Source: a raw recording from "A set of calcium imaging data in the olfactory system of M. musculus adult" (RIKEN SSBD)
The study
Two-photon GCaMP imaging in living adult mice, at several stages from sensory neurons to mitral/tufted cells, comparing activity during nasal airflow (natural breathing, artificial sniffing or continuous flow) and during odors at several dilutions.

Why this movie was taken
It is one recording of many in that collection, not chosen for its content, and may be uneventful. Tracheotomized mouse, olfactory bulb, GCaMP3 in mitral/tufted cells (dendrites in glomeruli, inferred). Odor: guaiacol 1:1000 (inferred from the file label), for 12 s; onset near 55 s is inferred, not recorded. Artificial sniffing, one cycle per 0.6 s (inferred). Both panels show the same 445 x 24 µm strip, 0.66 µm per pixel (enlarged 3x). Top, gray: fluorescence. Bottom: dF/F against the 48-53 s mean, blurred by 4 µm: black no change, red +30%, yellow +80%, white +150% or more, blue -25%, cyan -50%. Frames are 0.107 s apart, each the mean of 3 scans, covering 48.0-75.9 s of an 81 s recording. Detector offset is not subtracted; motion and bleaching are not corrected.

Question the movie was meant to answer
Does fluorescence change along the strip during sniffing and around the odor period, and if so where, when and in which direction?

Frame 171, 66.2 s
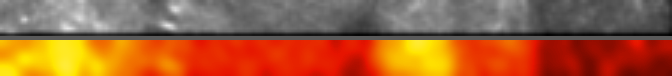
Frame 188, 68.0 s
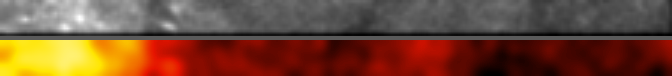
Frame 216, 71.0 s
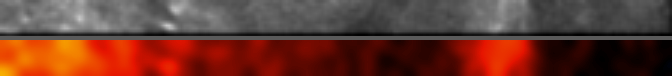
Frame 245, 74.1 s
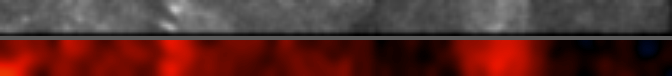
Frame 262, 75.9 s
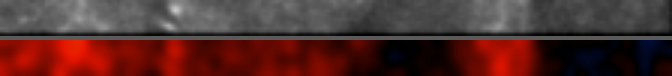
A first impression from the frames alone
At odor end one glomerulus skips a single sniff, then returns with sniff pulses about twice as large as before odor and a raised level. Frames: the far glomerulus pulses fully at 67.0 s, has no pulse near 67.6 s, is close to baseline at 67.9-68.0 s, then pulses to about 42-64% from 68.3 s on and still reaches about 50% at 74.3-75.0 s, against about 10% before odor. The neuropil before the gap does not skip that sniff, so the inhalation itself did not fail. The odor-dominant glomerulus drops out and stays out. Established: periglomerular and short-axon cells can suppress tufts, and receptor neurons adapt. Inference: a brief off-inhibition, or receptor neurons of one type left refractory for one cycle, followed by a lasting gain in airflow drive. Plain lingering odor does not easily explain a silence followed by growth over several sniffs.

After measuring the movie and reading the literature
Glomerulus nearly skips one sniff, then pulses stronger
When a 12-second odor ends, one unit of the mouse olfactory bulb almost misses a single sniff and then pulses about twice as strongly as before the odor, in four of four repeats at one site in what appears to be one mouse; the cause was not tested.

The cause of this event cannot be settled from these movies: there is no blank-valve trial, no airflow or odor trace, and no recording of the receptor axons. What can be settled is that the event is real and repeats in four of four trials, at one site, with one odor.

Before guaiacol, the far glomerulus follows each artificial sniff with a pulse of about 25%. During odor it pulses at about 58-60% on a raised level. On the first cycle after the last full odor sniff it nearly fails: 0.14, 0.11, 0.21 and 0.19 in trials 6 to 9, each smaller than the smallest of ten pre-odor pulses in the same trial, though only narrowly in trials 8 and 9. It is a strong attenuation, not complete silence, and fluorescence returns to about the baseline mean, not below it. The next pulse is already 0.50-0.54, and later pulses are 2.03 to 2.53 times pre-odor. The mean level climbs over three to four sniffs and then slowly falls. Correcting for calcium decay leaves the skip in place; motion, saturation and repeated frames do not explain it, and three-scan averaging acts equally on neighboring tissue that keeps its pulse.

Two parts of the first description are too strong. The odor-dominant glomerulus also skips, in four of four trials. The gain is largely shared: neuropil rises 1.77 to 1.92 times, and the far glomerulus exceeds it only modestly, though in every trial. What distinguishes the far glomerulus is the combination of skip and large return.

Timing is informative but not decisive. Odor advances the pulses, by about 0.09 s in neuropil and 0.05 s in the far glomerulus. In the skipped cycle the neuropil pulse still has odor timing, so it may be residual guaiacol and cannot certify a normal air sniff. Afterwards the far glomerulus is near airflow phase and neuropil is intermediate. This allows either enhanced airflow drive or weak leftover odor.

Fading odor with a simple graded response cannot give less in one cycle than in the next. I favor, without proof, receptor adaptation that briefly leaves input below threshold, followed by recovery while guaiacol lingers. A valve transient is a serious rival: the switch occurs at the same sniff phase in every trial, so repetition does not exclude it, and pressure changes on odor removal are known to drive selected glomeruli (PMC6768483). Off-inhibition is possible but unrecorded.

The likely source paper could not be read. Opened papers describe post-odor, OFF, habituated and pressure-driven responses; the skip-then-larger sequence was not in the passages read.

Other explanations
1. Glomerular or lateral off-inhibition, or mitral/tufted afterhyperpolarization, for about one cycle, then a lasting airflow gain (about 15%). For: glomerulus-shaped boundary; airflow phase kept with 2.03-2.53 times amplitude; juxtaglomerular OFF cells exist (PMC3578271). Against: no fall below the baseline mean; gain largely shared with neuropil; PMC8059884 found M/T suppression nearly always mirrored in glutamate input. No interneuron or input recording here.
2. Valve or flow disturbance at odor offset (about 25%). For: odor onset falls at nearly the same sniff phase in 4 of 4 (0.32-0.37 s after the predicted peak), so a switching transient would repeat exactly and the four repeats do not exclude it; the odor-dominant glomerulus also loses its pulse in 4 of 4; the remaining neuropil pulse has odor timing; pressure changes at odor removal drive some lateral glomeruli up to 3 times breathing size (PMC6768483). Against: the sniff period is unchanged (0.6006-0.6008 s); no weakened pulse just before odor onset; a one-cycle disturbance would not explain about 8 s of gain unless flow stays altered, and the odor-dominant glomerulus returns to only 1.09-1.30 times.
3. Plain lingering odor with a monotonic response (about 7%). Against: less response in the skipped cycle than in the next, 4 of 4.
4. Motion, saturation, frame repeats, averaging or calcium decay (under 3%): checks.

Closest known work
Nearest opened: PMC6768483. Lateral-bulb receptor-axon glomeruli respond after odor removal, traced to airflow or pressure change, some up to 3 times breathing amplitude. Same: selected glomeruli active after odor with an airflow component. Differs: input axons, mainly low odor concentration, no one-sniff silence in the passages read. Left as new: the sequence of one nearly skipped sniff and then larger pulses in one M/T glomerulus.
PMC8059884 (opened, passages): prolonged, facilitating or suppressive glutamate signals by glomerulus. Differs: no skip followed by gain in those passages.
PMC3578271 (opened, passages): OFF responses in 3% of responding juxtaglomerular cells and 2% of glomerular regions. Differs: transient rise at offset.
PMC4585128 (opened, passages): peripheral habituation after 30 s odor, lasting minutes. Differs: reduced odor responses, not larger sniff pulses.
PMC6597857 (opened, passages): post-odor transients ascribed to incomplete clearance.
PMC3610170, PMC8127944, PMC7378796: opened at passages, no equivalent there. PMC11908152: no match for offset terms.
From memory only: Patterson et al. 2013, odor afterimages, a lead for the prolonged phase.

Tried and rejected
Motion, saturation, repeated frames. Decay masking. Loss of the sniff clock. Trial accident (4 of 4). Claim of a skip unique to the far glomerulus: rejected, since the odor-dominant glomerulus skips in 4 of 4. Claim that the gain is unique: rejected, since neuropil gains 1.77-1.92 times. My earlier claim that the far end also skips: withdrawn, too weak to judge. The phase test did not decide between airflow and weak odor. Neuropil pulsing as proof of a normal inhalation: weakened by its odor-like timing.

